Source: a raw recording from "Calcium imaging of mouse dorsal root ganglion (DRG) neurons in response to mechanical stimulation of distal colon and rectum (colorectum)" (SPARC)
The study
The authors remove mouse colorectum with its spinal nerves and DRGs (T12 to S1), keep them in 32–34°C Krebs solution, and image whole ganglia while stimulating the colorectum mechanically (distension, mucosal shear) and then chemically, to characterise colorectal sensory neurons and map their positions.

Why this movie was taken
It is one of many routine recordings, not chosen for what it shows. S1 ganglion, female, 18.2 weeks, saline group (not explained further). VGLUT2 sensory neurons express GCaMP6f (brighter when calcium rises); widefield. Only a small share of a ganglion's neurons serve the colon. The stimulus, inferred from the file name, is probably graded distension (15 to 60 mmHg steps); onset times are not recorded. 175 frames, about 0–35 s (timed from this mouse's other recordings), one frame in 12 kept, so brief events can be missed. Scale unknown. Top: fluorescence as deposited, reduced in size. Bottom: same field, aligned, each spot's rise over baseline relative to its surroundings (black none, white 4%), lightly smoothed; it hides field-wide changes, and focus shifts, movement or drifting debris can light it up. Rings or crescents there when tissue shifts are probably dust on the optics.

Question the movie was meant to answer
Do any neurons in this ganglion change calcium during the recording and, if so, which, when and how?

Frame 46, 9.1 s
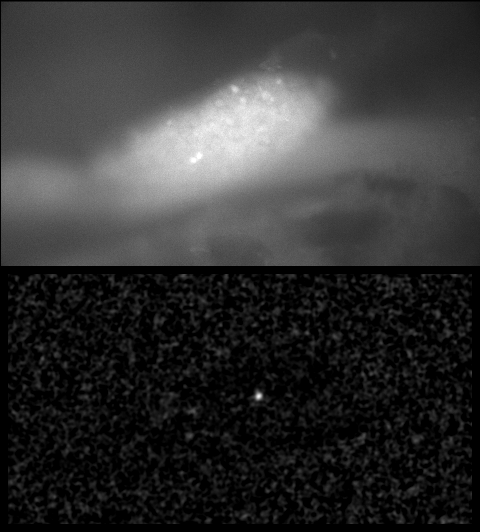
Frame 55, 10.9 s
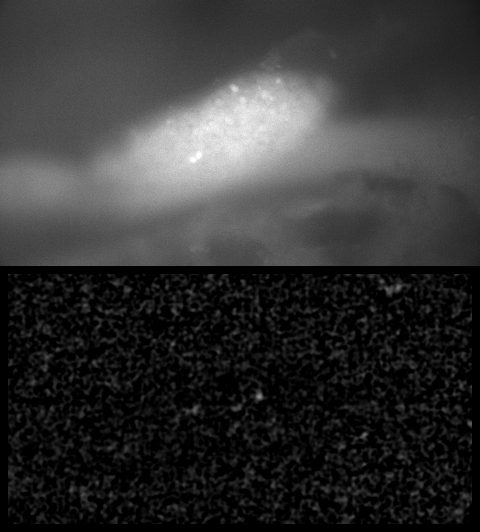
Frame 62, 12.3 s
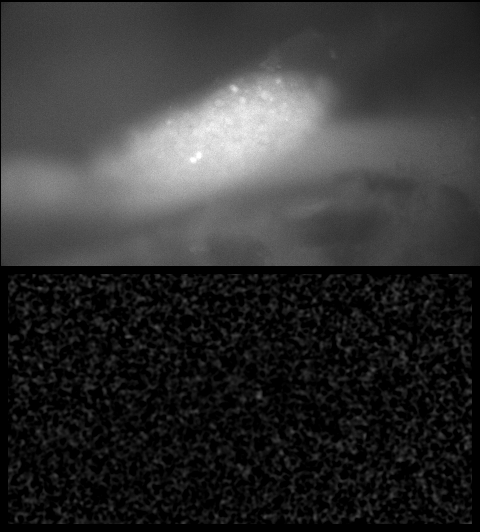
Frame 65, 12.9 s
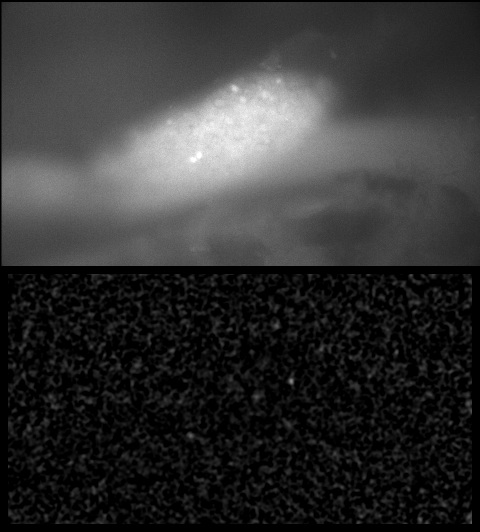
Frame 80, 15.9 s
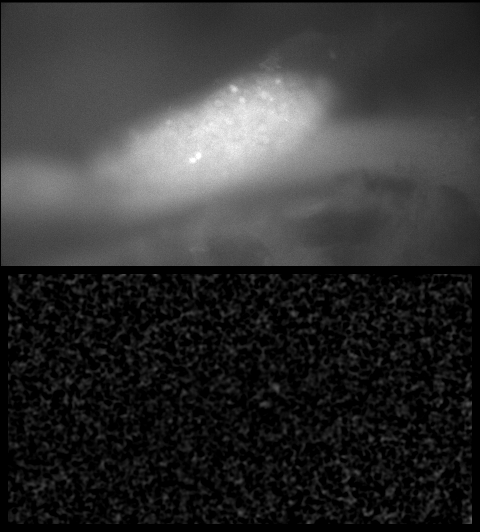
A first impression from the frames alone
One soma fires mostly within the tissue pulls, sooner at each pull, but most in the third rather than the largest. Seen: compact transients fixed in place. First clear firing comes about 3 s after the first slide (8.9 s), 0.6 s after the second (12.7 s), 0.3 s after the third (18.9 s), and in the same frame as the fourth (25.1 s). It gives one event in step 1, four in step 2, a summating train in step 3 and four in step 4, none in the three pauses between steps, and two more after the last step (32.4 and 34.6 s). Established: stretch-sensitive colorectal afferents often respond faster and more strongly to higher pressure. Inference: this is the best distension-afferent candidate here, but its smaller output in the largest pull means shorter latency and total output come apart. Adaptation of the ending, fatigue, a yielding gut wall or spontaneous firing could all contribute. Pull size is only a stand-in for pressure, and the map's smoothing can shift an onset by about a frame.

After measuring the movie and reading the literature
A gut-stretch neuron with an unreliable response pattern
One sensory neuron in a mouse sacral ganglion fires mostly during four apparent steps of colon stretch, but its steadily shortening delay and its weaker response to the biggest stretch did not return in the one other recording where the stretch series was run.

A sensory neuron that serves the gut wall should fire when the gut is stretched, and more as stretch grows. The first reader picked one soma in an S1 ganglion that fires mostly during four tissue slides, sooner at each, yet most in the third.

The key tests, alignment to a pressure log and steps in random order, cannot be run here, so stretch as the cause is inferred.

The firing is real. In the deposited fluorescence the soma gives transients up to 7.9% against 0.5% noise. Of 257 control spots 14 show more than two such frames, the strongest of them on two other active cells. The slides are real too: four displacements of rising size, about 5 s long and 6.5 s apart, which fits the authors' four 5-s pressure steps. Fifteen of 17 event peaks fall within steps and none in the three pauses; the four steps give 0.8, 6.5, 20.6 and 10.0 %.s. The description stands, although locking within this movie alone is weak (p=0.02 to 0.07, depending on the window).

The one other distension recording of this ganglion decides the interpretation. It very probably shows the same cell, because its event footprint lies within 0.25 pixel in all four movies. Steps 3 and 4 again give large responses, and both runs together are locked to the steps (p=0.024). But the fourth step now gives the most (77 against 52 %.s), the second is weaker than the first, firing persists through the last pause, and locking in that run alone is not significant (p=0.13). The first two latencies run the other way, about 2.0 then 3.2 s, and at the third step the cell fires a frame before the ganglion moves. Movement is thus a clock good to a few tenths of a second, and latencies of 0.6, 0.2 and 0 s cannot be ranked. What survives is a weak, late response to weak stretch and a stronger response to strong stretch, which is ordinary.

The smaller fourth response here is best read as run-to-run variation; why it varies is untested. Focus loss is unlikely, since single events in step 4 are as tall as in step 2.

The soma is active in both mucosal-flow recordings but clearly flow-related in only one. That hints at a mixed stretch-and-shear cell, a class reported absent from S1, on too little evidence to claim it. The source paper already describes distension-responsive afferents and their classes; I found no analysis of latency or spontaneous firing in its text. One cell, a new case of a known kind.

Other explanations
1. Slow spontaneous firing not driven by distension (about 20%): for, recurring 1.2 to 1.4 s intervals, firing after the steps and before flow, weak single-run locking. Against, joint p=0.024, no event in the main movie's pauses, large rises at steps 3 and 4 in both runs.
2. Motion, dust or focus artefact (under 3%): transients rise and fall at constant displacement, and a compact footprint recurs at one place in 4 movies. Spots that follow the slide grow monotonically to step 4. Focus loss would shrink single events in step 4; it does not.
3. Fatigue or adaptation lowering step 4 as a stable property of the cell (about 10%): for, the long step-3 train precedes a weaker step 4 here. Against, a larger step-3 response precedes a still larger step 4 in the repeat. Fatigue confined to this run is not excluded.
4. Different cells at different depths in the two runs (about 5%): Lyr1 and Lyr2 may be two focal planes (inference); centroids within 0.25 px and footprint correlation 0.73 speak against it.
5. Yielding gut wall or faulty pressure delivery: untestable without pressure; displacement still rises to 4 px.

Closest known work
PMC7991386 (opened), nearest: same laboratory, mouse line, preparation and stepped distension; reports classes of distension-responsive afferents, which covers the core finding. Left as new: only this one cell's step-by-step record and its failure to repeat.
PMC6513768 (opened, passages only): 791 lumbosacral afferents, same steps; S1 had low- and high-threshold muscular and mucosal cells but no muscular-mucosal cells. Same: S1 distension-responsive soma. Differs: this soma is also active in shear runs, though flow-related in only 1 of 2.
PMC12401814 and PMC6288476: seen as search results only, not opened.

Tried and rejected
Residual motion as cause: no match to events. Other bright map spots as step-locked cells: most in the main movie grow with displacement and look like dust or edges. 20200403 S1 distension: map dominated by such motion features, so no base rate for step 3 above step 4. 20200930 L2 distension: slides seen only at about 21 to 26 s, steps unreadable.
Processing: the panel's temporal smoothing can shift an onset by about a frame and the map saturates at 4%, so I measured the deposited, unsmoothed panel. Keeping 1 frame in 12 limits timing to 0.2 s and merges events in step 3; it is unlikely to hide single spikes, since transients last about 1.3 s in the paper. Widefield blur dilutes amplitudes. None of these would produce the transients.
A first left-border print averaged the wrong axis, redone; scripts at checks failed and were rerun.

